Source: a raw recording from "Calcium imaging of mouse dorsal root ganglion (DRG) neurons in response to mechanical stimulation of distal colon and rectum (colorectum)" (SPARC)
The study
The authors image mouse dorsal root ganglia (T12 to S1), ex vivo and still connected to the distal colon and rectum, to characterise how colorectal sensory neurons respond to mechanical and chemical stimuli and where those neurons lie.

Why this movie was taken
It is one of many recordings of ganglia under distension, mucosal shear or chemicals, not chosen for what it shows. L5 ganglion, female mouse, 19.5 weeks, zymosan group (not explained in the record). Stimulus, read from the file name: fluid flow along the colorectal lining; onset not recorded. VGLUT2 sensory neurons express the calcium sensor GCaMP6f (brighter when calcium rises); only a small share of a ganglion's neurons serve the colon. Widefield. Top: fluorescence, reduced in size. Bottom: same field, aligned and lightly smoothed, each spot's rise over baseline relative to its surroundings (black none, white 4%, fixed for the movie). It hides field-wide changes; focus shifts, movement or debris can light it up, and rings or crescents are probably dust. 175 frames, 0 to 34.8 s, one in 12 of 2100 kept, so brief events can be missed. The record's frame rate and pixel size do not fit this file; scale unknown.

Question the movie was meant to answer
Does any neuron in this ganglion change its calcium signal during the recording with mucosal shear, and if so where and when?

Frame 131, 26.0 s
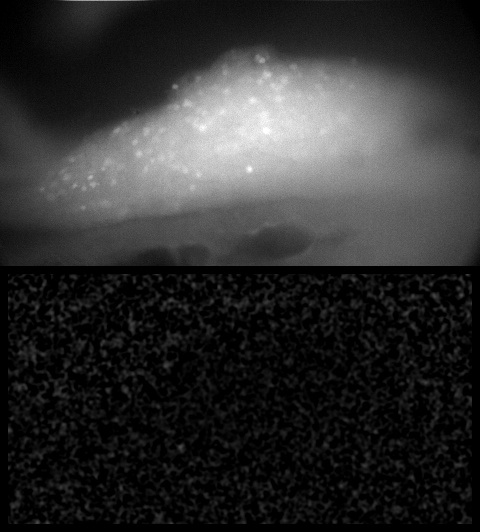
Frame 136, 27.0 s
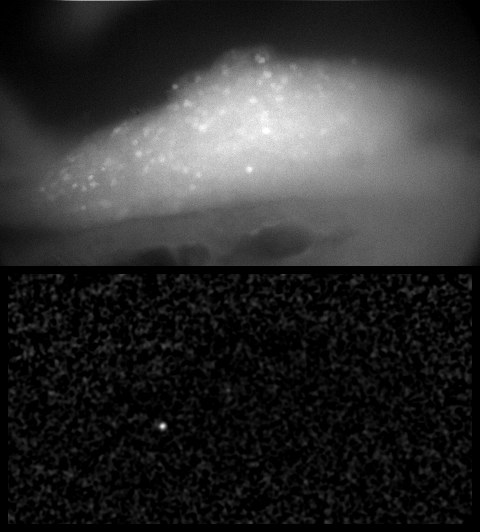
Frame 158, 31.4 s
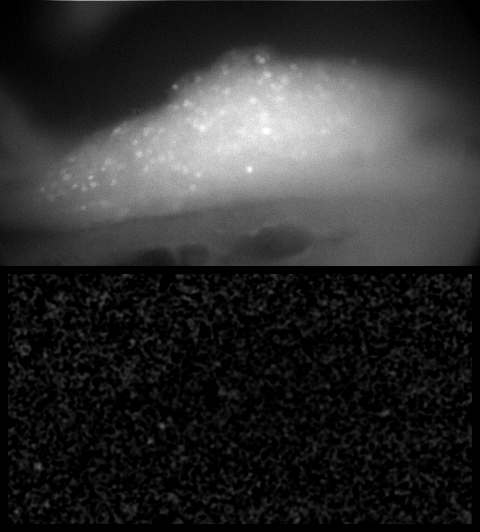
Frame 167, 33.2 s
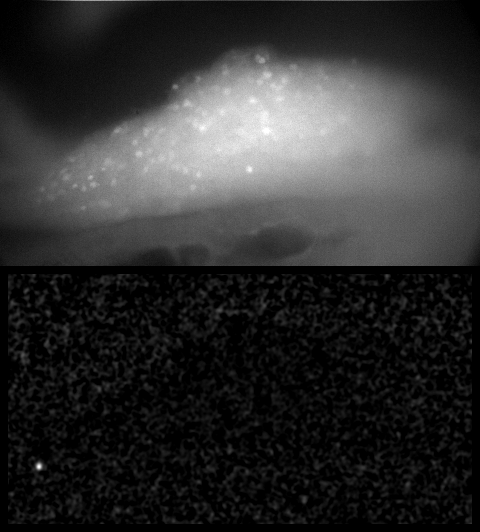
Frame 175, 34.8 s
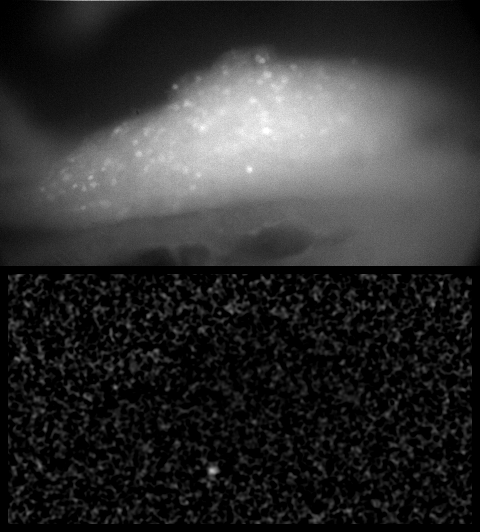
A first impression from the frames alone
The same neuron position is active in both shear and distension recordings, in a ganglion expected to hold few colorectal afferents. Seen: a visible soma rises from 26.4 s, plateaus to about 28.4 s and fades by 31.4 s. According to the summary, the same position lights up in a second shear recording and two distension recordings. Known, as cited in the notes: an earlier study found only 7 of 791 colorectal afferents in L5, all high-threshold distension-sensitive. Inference: this could be an L5 colorectal afferent answering both stimuli, perhaps with its threshold lowered by zymosan; a stretch-sensitive cell excited because flow also distends the gut; or a spontaneously active neuron serving another tissue.

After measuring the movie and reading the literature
One L5 cell ignores the strongest gut stretches
The same small spot on one nerve-cell body in a spinal sensory ganglion brightens in four of four recordings, two with fluid flow through the gut and two with gut stretching, but it brightened at none of the four strongest stretches, so it is not shown to sense stretch in the colon, and whether flow drives it could not be tested.

A neuron in L5 that senses both flow and stretch in the colon would be unusual: the nearest survey found seven colorectal afferents there among 791, all high-threshold stretch cells. What this dataset cannot give comes first. There is no unstimulated recording, no flow or pressure log and no tracer, so neither ongoing activity nor a colonic origin can be shown directly.

The observation holds in four of four L5 recordings. In the shear movie a spot on a visible cell body rises at 26.4 s by about 7% and fades over some five seconds. The other three register within half a pixel and peak on the same pixel. One event, in the first distension run, is weak and follows small alignment jumps. The rise lies slightly below the soma's centre, so an overlapping cell is possible.

The reading as a cell answering both stimuli is not supported. Distension moves the ganglion, and the authors' alignment leaves a border that dates the two strongest steps. The cell shows no new rise at any of the four strong steps in two runs, and the resting contrast of its soma and neighbours is little changed, so loss of focus does not explain the silence. Cells of the combined class should answer all pressures, and high-threshold cells the upper ones. Its onsets also differ between runs, 8 s and 15 s, and three other L5 cells are active before any displacement.

Several measurements point the other way. Both distension onsets fall inside the inferred weaker steps, which chance would give about three times in ten. In the second shear run this cell and another, well separated, rise at the same frame, as a common trigger such as flow onset would produce. The 9.2 s difference between shear runs counts against a flow response only if flow was timed alike, which is not known. My locking test proved weak: 10 of 23 spots in L6 passed, but so did 17% of random positions there and more in L5, and one other L5 spot does fire during step 3.

I therefore put activity not tied to distension, ongoing or from another tissue, at about 55%, a flow-sensitive cell with separate ongoing firing at 22%, and a true two-stimulus afferent at 12%. Ongoing activity is familiar in sensory ganglia, about 10% of L4 neurons in control mice in vivo, so little is new. The effect of zymosan is untested. The claim covers one cell: activity during both kinds of recording does not by itself make it colorectal. Repeated runs with logged valve times and a no-flow control would decide.

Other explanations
1. Mucosal (flow) afferent, with separate ongoing firing in the distension runs. For: large, long events in 2 of 2 shear runs; shared onset at frame 87 with one other cell in Lyr2; in the main movie a second cell first crosses threshold at frame 137, four frames later (half-rise 143). Against: onsets 46 frames (9.2 s) apart between runs, which counts only if flow was timed alike; a third main-movie cell starts at 169. About 22%.
2. L5 colorectal afferent answering both flow and distension (muscular-mucosal). For: active in 4 of 4 movies; distension onsets inside inferred steps 1 and 2. Against: such cells should answer all four pressures; 0 of 4 strong steps, and a different early step in each run. About 12%.
3. High-threshold distension afferent with threshold lowered by zymosan. Against: 0 of 4 strong steps; no saline L5 movie. About 3%.
4. Delayed, fatiguing or contraction-driven response. Compatible with irregular timing and with the shared frame-87 onset; untestable without pressure traces. About 7%.
5. Motion, focus or dust for all events: about 1% (round spot, same pixel in four movies, little drift in shear runs). For the Lyr1 distension event alone about 20%.
6. Different cells at one position: unlikely, since the peak and its offset from the soma agree in 4 of 4; a cell overlapping the visible soma is not excluded.

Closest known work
Nearest: PMC6513768 (opened): same preparation, indicator and stimuli; 791 afferents, 7 (0.9%) in L5, all high-threshold muscular. Same: L5 ganglion under distension and flow. Differs: class counts, not one cell's timing across runs; no spontaneous activity in the passages read.
PMC7991386 (opened): same setup; gives the rule that muscular-mucosal cells answer flow and all four pressures.
PMC11017743 (opened): in vivo GCaMP6s in L4; 10.2% of neurons classed as spontaneously active in controls, 31.5% after CFA. Same: calcium transients without a stimulus. Differs: in vivo, L4, paw inflammation, confirmed with lidocaine.
PMC7811974 (abstract only): spontaneous activity in rat S1/L6 neurons supplying skin and viscera in colitis.
Left as new: only that one L5 cell is active in four runs without a rise at the strong steps, a caution about this dataset rather than a new phenomenon.

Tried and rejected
Lock permutation test: rerun with one measure for all ganglia. L6 spots locked 10 of 23, but random L6 positions 26 of 150 (17%), and random L5 positions 30 and 40 of 150, because step-linked motion inflates it. The excess in L6 is real but modest, so I no longer rest the case on this test. My earlier 11 of 23 used the smoothed panel.
L5 is not free of step-timed spots: 2 of 7 in Lyr1 (one, at (77,171), fires during step 3) and 1 of 3 in Lyr2 pass the test; the spot near (228,124), in both movies, looks like a dust crescent.
Lyr1 and Lyr2 as simultaneous planes: rejected; the cell's traces differ (correlation 0.13, -0.17).
Projection, averaging or excerpting: the bottom panel was used only to find spots; timing and size come from the single-frame top panel. That panel is reduced in size, already aligned, and keeps one frame in 12, so small or brief events in the strong steps could be missed; this could not create a seconds-long rise at one pixel in four files.
Flow onset from the top row of shear movies: abandoned as an alignment fill-in. T13 0617 shear: six spots, scattered onsets, no usable shared onset.

